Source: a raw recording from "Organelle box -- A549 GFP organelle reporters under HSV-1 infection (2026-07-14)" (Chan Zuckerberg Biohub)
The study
Live A549 human lung adenocarcinoma cells, each well carrying one GFP-tagged organelle marker, are left uninfected or infected with mCherry-tagged herpes simplex virus 1 (HSV-1) at MOI 3 and imaged on a spinning-disk confocal.

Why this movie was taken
It is one of 17 uninfected control fields for this marker, for comparison with 32 infected fields. Nobody chose it for what it shows. Top left: GFP-tagged ATP1B3, a plasma membrane marker, as a maximum projection that may not span the cells' whole depth. Top right: label-free phase, one plane. Bottom left: the virus's mCherry channel, which would report infected cells, one plane. Bottom right: Hoechst (DNA), one plane. Seven frames, at 0, 3, 6, 9, 12, 15 and 18 h after virus was added to the infected wells; 0.351 µm per pixel before any display reduction. Cells can move, divide or detach unseen between frames. Fluorescence is reduced in size and shown at gamma 0.7 with fixed contrast, so the brightest parts can saturate. Bleaching, drift and focus are not corrected. Fields of one well may overlap and are not independent replicates.

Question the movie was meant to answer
Without virus, what do the ATP1B3 signal, the cells and their nuclei look like over 18 h, and what, if anything, changes?

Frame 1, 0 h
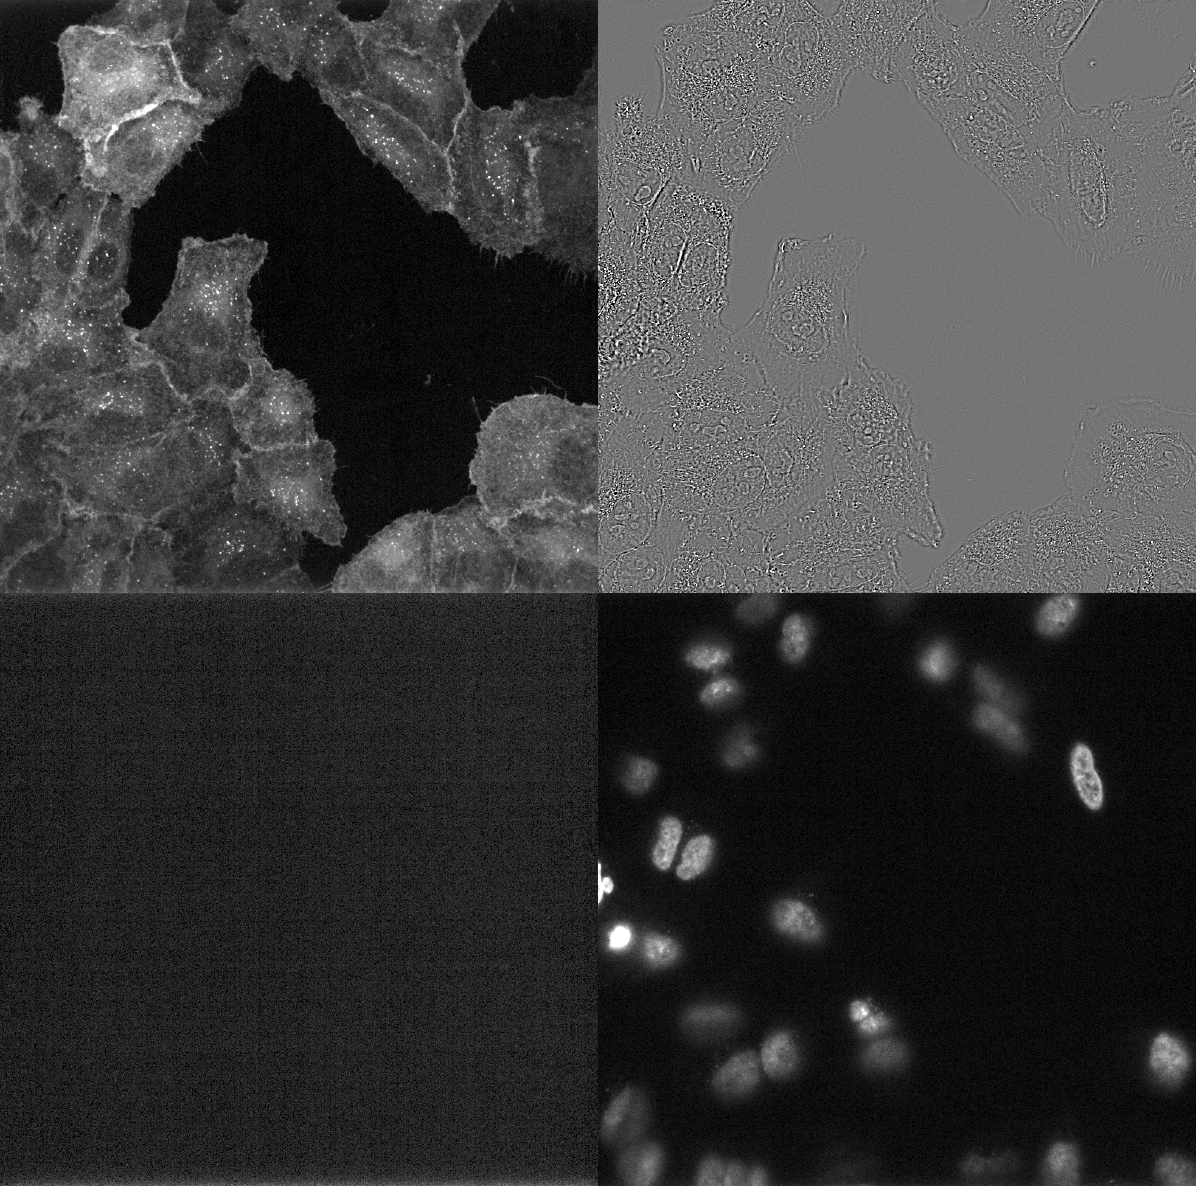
These A549 cells, derived from lung epithelium, form a patchy sheet around open substrate, and their tagged protein ATP1B3 is the β3 subunit of the Na⁺/K⁺-ATPase. From other work, β subunits help the catalytic α subunit fold, leave the ER and reach the surface, where the pump exports three sodium ions and imports two potassium ions per ATP. HSV-1 can remodel host membranes and nuclei, so this uninfected field asks how much surface, trafficking and nuclear organization shifts on its own over 18 h.

At the start, the cells are spread and mostly in interphase. ATP1B3 outlines them and is strongest along many cell-cell contacts, where two membranes meet and stand partly edge-on, so brightness there need not mean enrichment. Free edges carry fine spikes, probably filopodia or retraction fibres. Scattered intracellular puncta are probably endosomes, lysosomes or secretory carriers, although the marker alone cannot separate them. Expression varies between neighbours, with one pair at the upper left especially bright.

Most nuclei are oval with textured chromatin; blurred ones probably lie outside the focal plane. Very bright, compact DNA at the left margin suggests dying cells, though mitosis is possible, and one nucleus by the gap looks lobed or fragmented. The virus channel shows no cellular signal, as expected.

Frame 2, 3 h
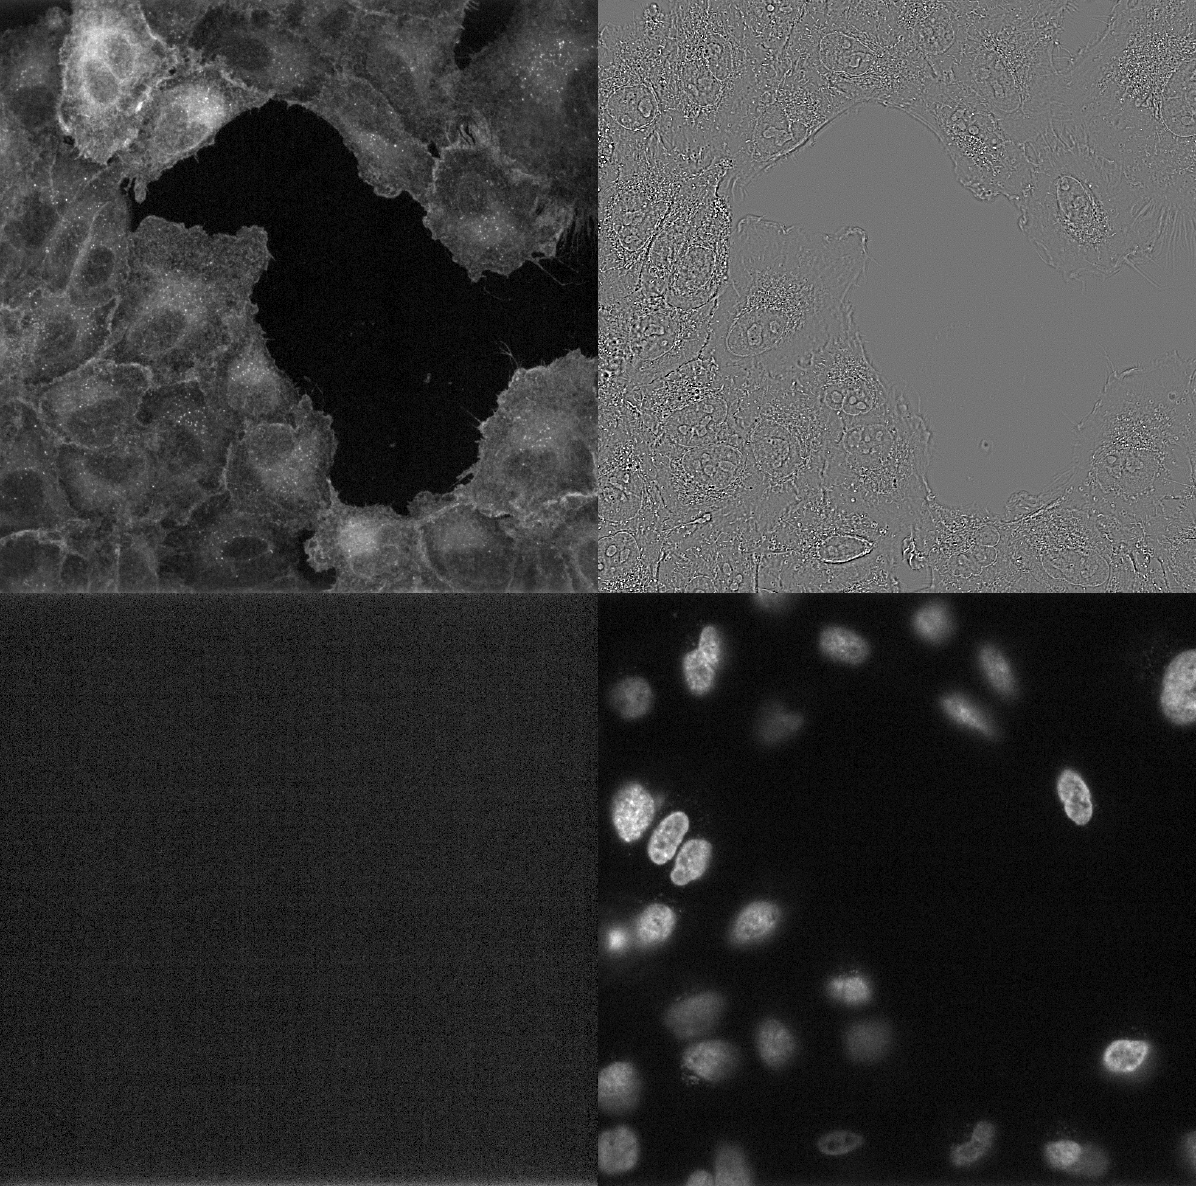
The sheet is remodelling by migration, and the cells are gaining ground on most of the open substrate, which falls from about 33% to 24% of the field. The cell jutting into the gap has spread a broad ruffled lamella toward the left-hand sheet, and cells along the lower edge have nearly bridged the lower channel. Actin-driven protrusion probably powers this, although actin is unlabelled. On the right, the margin has pulled back and left long ATP1B3-positive strands, probably retraction fibres.

ATP1B3 still marks edges and contacts, but the contact between the bright upper-left pair has dimmed as those cells changed shape; the upper of the two now clearly holds two nuclei. Across the sheet the marker is dimmer overall, and fewer than half as many bright puncta remain. Signal around nuclei has fallen too, so it is more noticeable rather than stronger. Altered trafficking could explain the loss of puncta, but so could projection depth or bleaching; Hoechst focus has barely changed on average.

Nuclei remain in interphase. The lobed nucleus by the gap persists, with nucleoli, in a spread cell, so it is lobed rather than fragmented. The compact DNA at the left margin has dimmed to one small body, without visible daughter nuclei to support mitosis. No viral signal appears.

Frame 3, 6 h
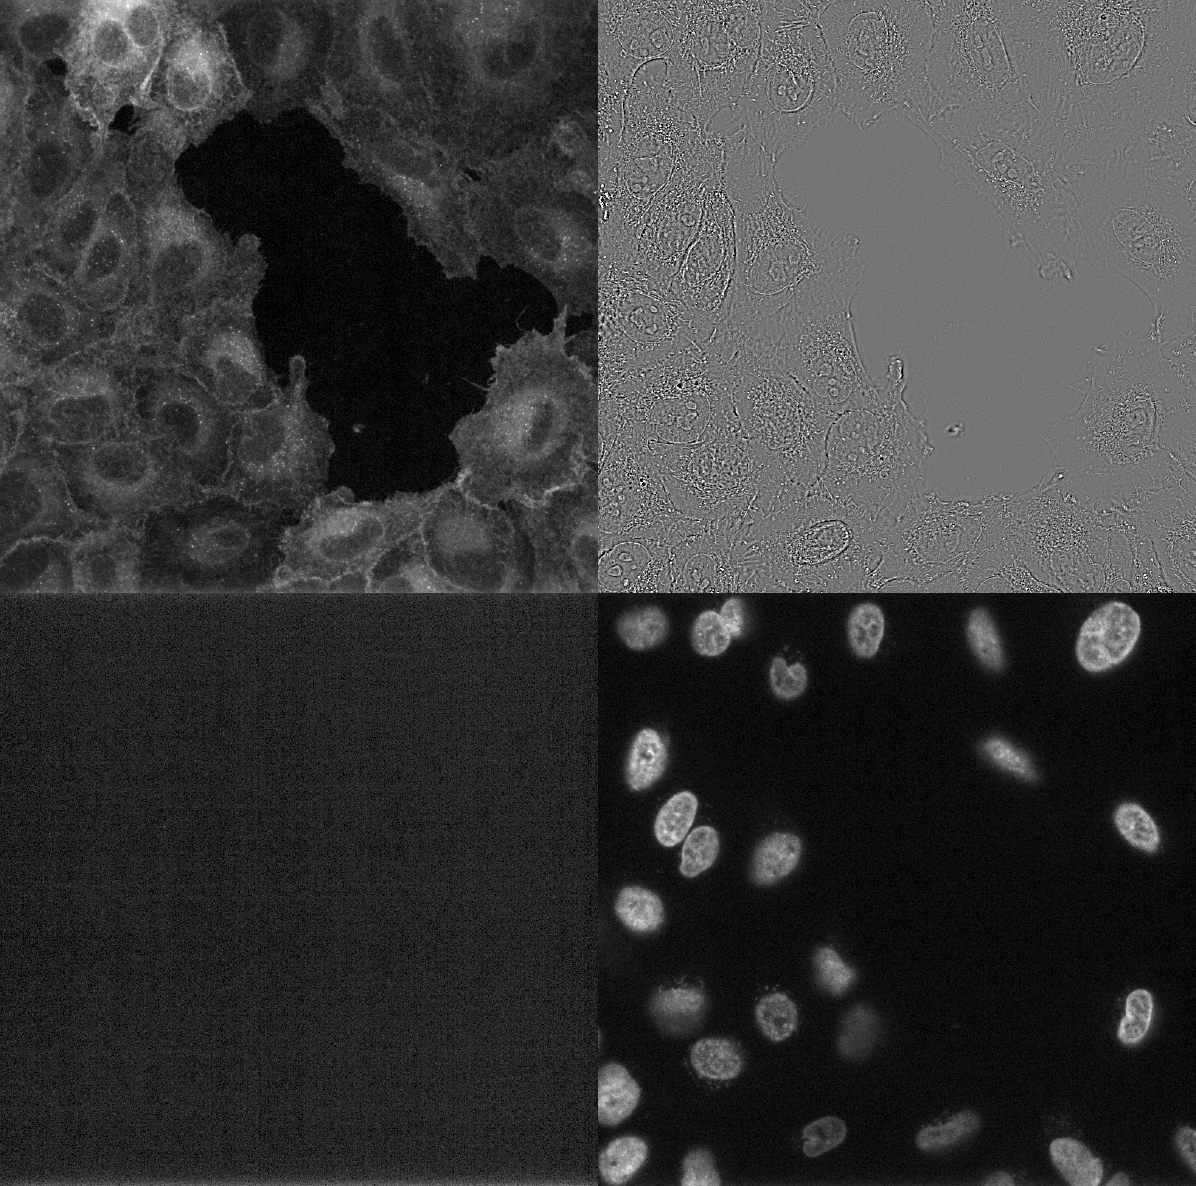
The sheet is closing the gap unevenly by migration, and two of its cells are probably preparing to divide. The left-hand cell with the broad lamella has moved toward the bright pair, its nucleus travelling with it, and the channel between them is filled. Opposite, an elongated cell has advanced into the opening. The retracted right margin is largely reoccupied, leaving only a narrow passage, so that pull-back was temporary. Much of the left front barely moved.

In two neighbours below and left of the gap, the nucleoli and nuclear outline visible in phase at 3 h are no longer distinguishable, granular cytoplasm has gathered around each nucleus, and the chromatin looks mottled. This suggests prophase, although sharper Hoechst focus adds to the mottling.

ATP1B3 is dimmer, having lost about a third of its average brightness since 0 h and more at contacts and puncta. Perinuclear signal has also fallen, so dark nuclear outlines stand out because finer structures have faded, not because the pump subunit has visibly accumulated inside. Turnover, altered trafficking, a shifted projection depth or bleaching could contribute.

Several interphase nuclei are notched or lobed, including the lower-right cell's newly indented one; migration may deform them. Tiny Hoechst dots around some nuclei, also faintly present earlier, could be mitochondrial DNA or dye in lysosomes. With no viral signal, such nuclear shapes belong to the uninfected baseline.

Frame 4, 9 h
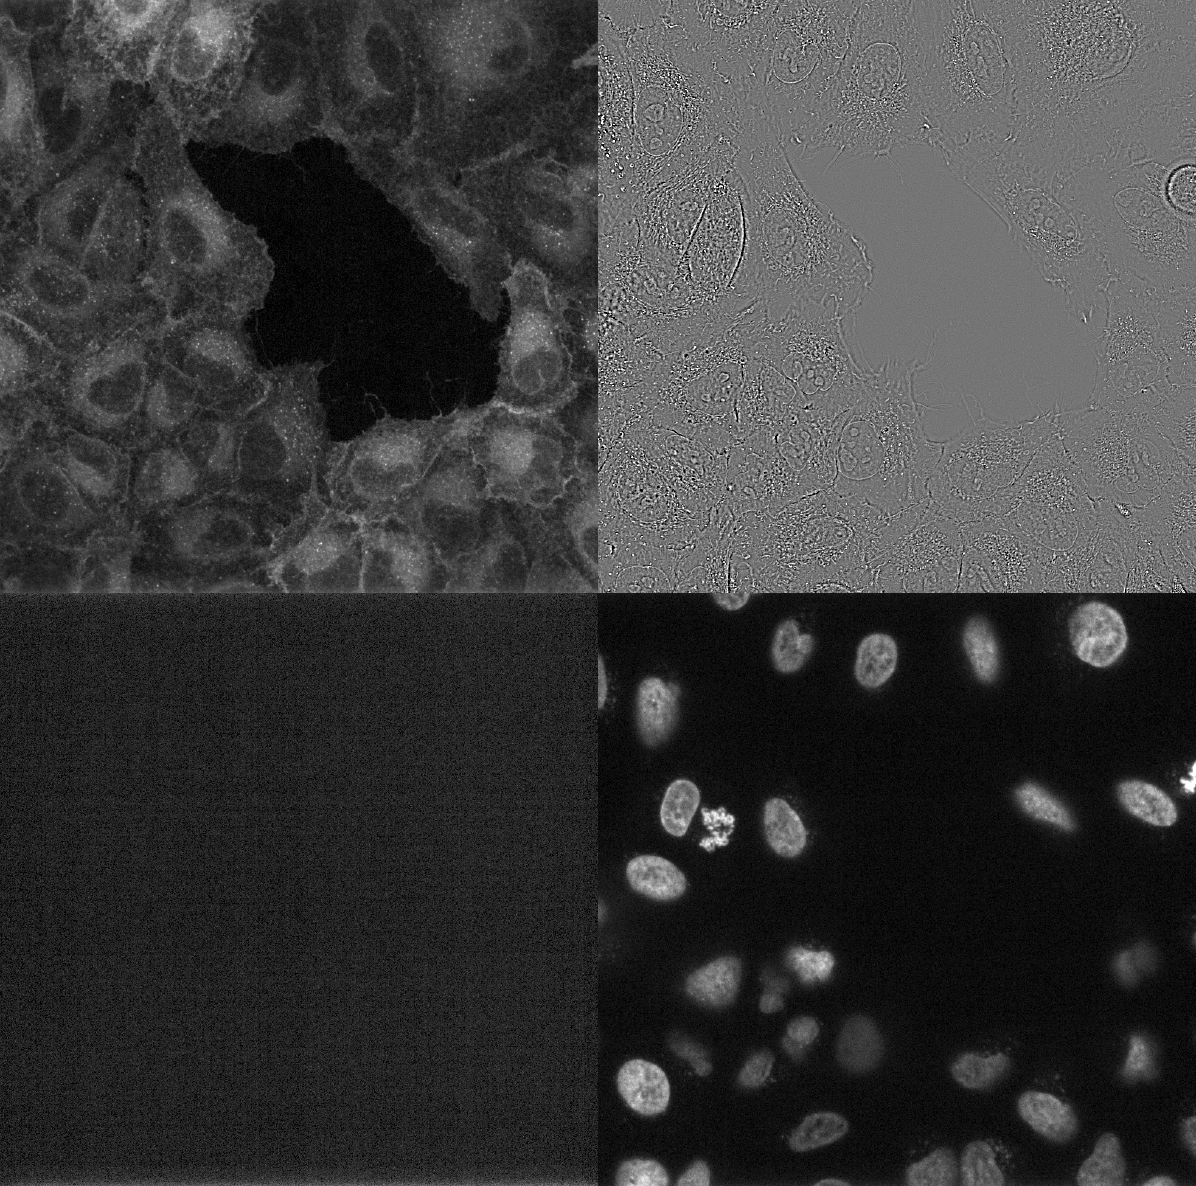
The uninfected sheet is now dividing as well as migrating. Below and left of the gap, the two neighbours with mottled nuclei have given way to four small, compact cells with smaller, irregular nuclei, and nucleoli are visible again in some of them. Two divisions within 3 h best explain this, although neither was caught in progress and migration could have brought a cell in.

In the left-hand cell pair, one interphase nucleus has given way to bright, knobbly DNA with no plate, probably prometaphase, when the nuclear envelope is gone and the spindle is gathering chromosomes. Apoptotic DNA usually forms smoother balls. At the right edge, a newly rounded cell also holds clumped bright DNA; mitosis is likely, though death is possible. Such rounding belongs in the baseline, since HSV-1 also rounds cells.

The lower cells have advanced into the gap with their nuclei, others following behind, and cells have filled its right-hand notch, leaving about 14% of the field open. Fine ATP1B3-positive strands cross the lower substrate, either filopodia or retraction fibres. ATP1B3 brightness has levelled off since 6 h, and the small new cells hold it in a patch beside the nucleus, where their cytoplasm may simply be thicker. No viral signal appears.

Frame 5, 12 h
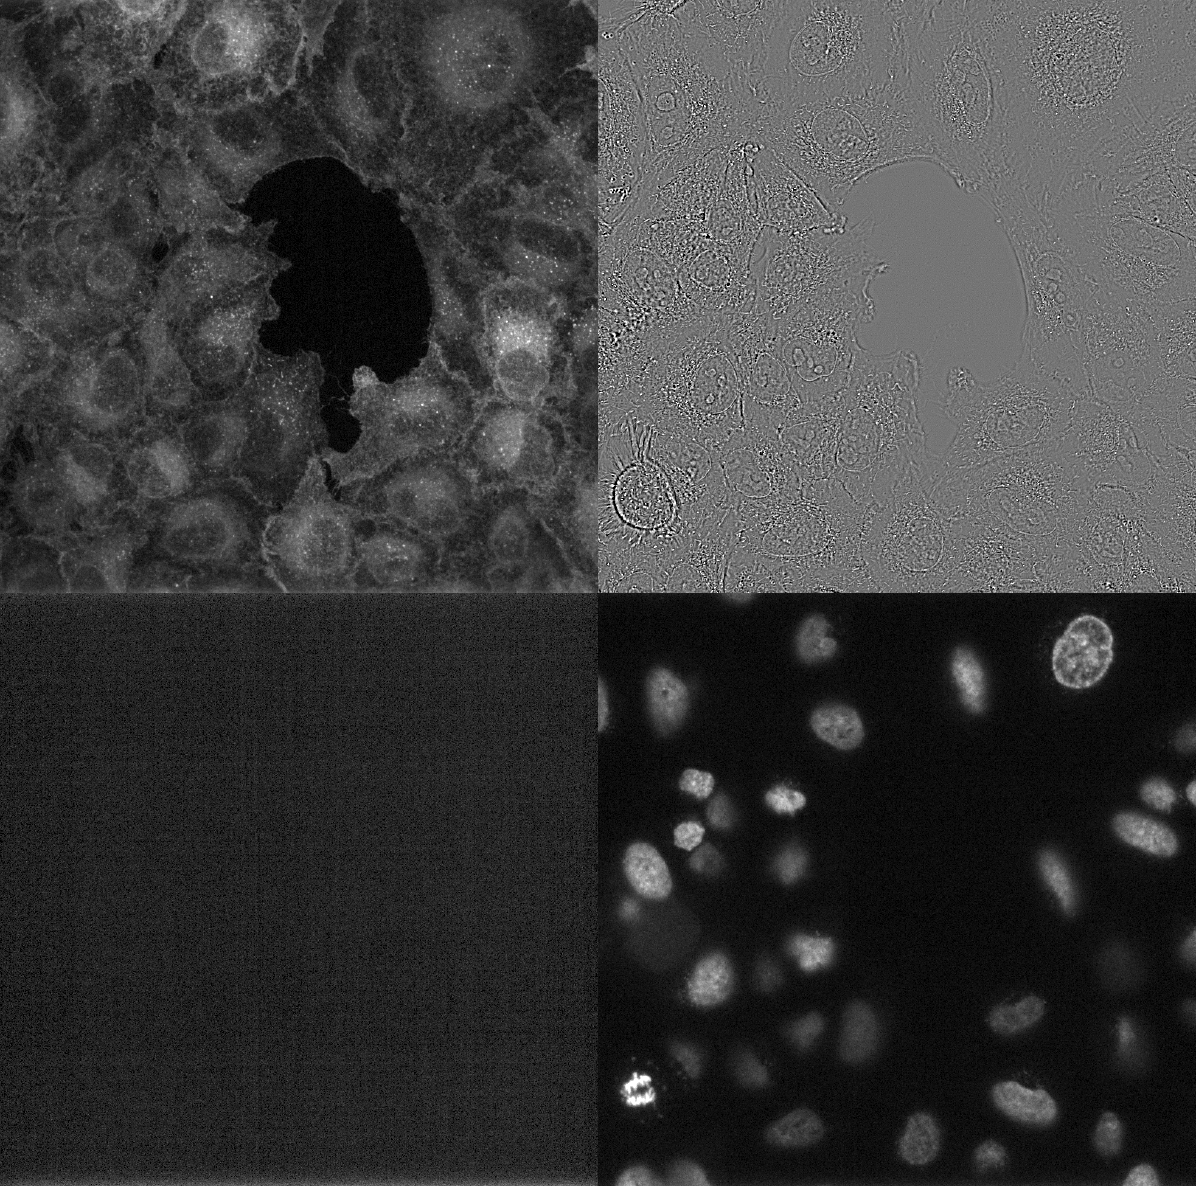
Division now adds cells to the sheet while migration closes the gap. Around the earlier prometaphase cell, three nuclei (the mitotic one, its interphase partner and the cell bordering the gap) have given way to six small, often knobbly ones. Three divisions within 3 h best explain this, although sister pairs cannot be assigned with certainty. At the right edge, the rounded cell has flattened and two small nuclei lie nearby, so mitosis now looks likelier than death.

A lower-left interphase cell has rounded up on retraction fibres, its DNA condensed into two bands about 7 µm apart and still joined at their ends. This is either early anaphase or a prometaphase ring of chromosomes seen at an angle.

The gap has shrunk from about 14% to 9% of the field as the upper cell and the lower-right cell moved in with their nuclei. Its upper and right margins are now smooth arcs, suggesting tension, perhaps from an unlabelled actin cable, while the left still ruffles.

One large upper-right nucleus shows a sharp chromatin rim and clumps. Granular cytoplasm has drawn into a compact disc over it, hiding its outline and nucleoli in phase, so entry into mitosis is at least as likely as a focus effect. Without viral signal, this appearance belongs to the baseline.

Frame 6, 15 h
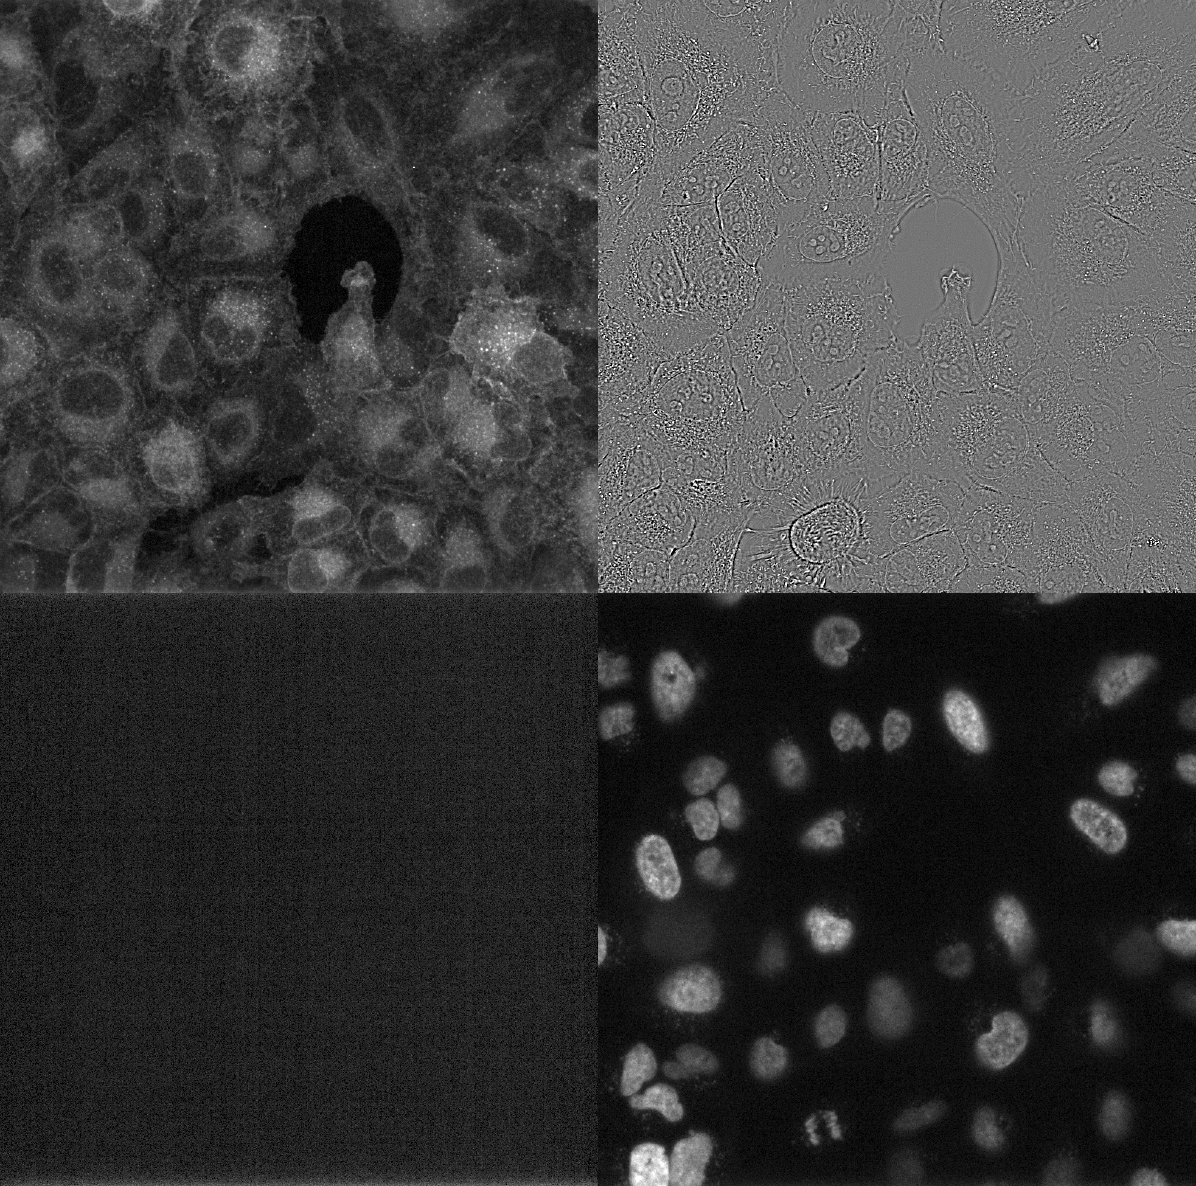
The sheet is still closing its gap from all sides while more cells divide. The opening is now about a third of its size at 12 h and mostly rounded, with the lower channel closed and a cell from below pushing a ruffled tip into it. The left margin is less ragged too, so edge tension may be joining protrusion; in other epithelia, cells tend to crawl at convex edges and contract like a purse string at concave ones (PMC12527913).

The upper cell that had moved into the gap probably divided: two smaller nuclei now flank a straight new contact where its single nucleus lay. The earlier banded mitosis at the lower left has given way to close-set interphase nuclei, one of them lobed, so that division was completed. Nearby, another cell has rounded on retraction fibres, its DNA split into two parallel sets about 7 µm apart, probably anaphase; a dark ATP1B3 cleft beside it suggests that rounding pulled it from its neighbours. The six earlier daughter-like nuclei are smoother, consistent with chromatin decondensing in G1.

The large rimmed upper-right nucleus is gone. A smaller nucleus lies close to its place and another has appeared at the field's edge, so it may have divided too, unseen. ATP1B3 brightness is little changed, with a brighter ragged edge on one right-hand cell that may overlap its neighbours. No viral signal appears.

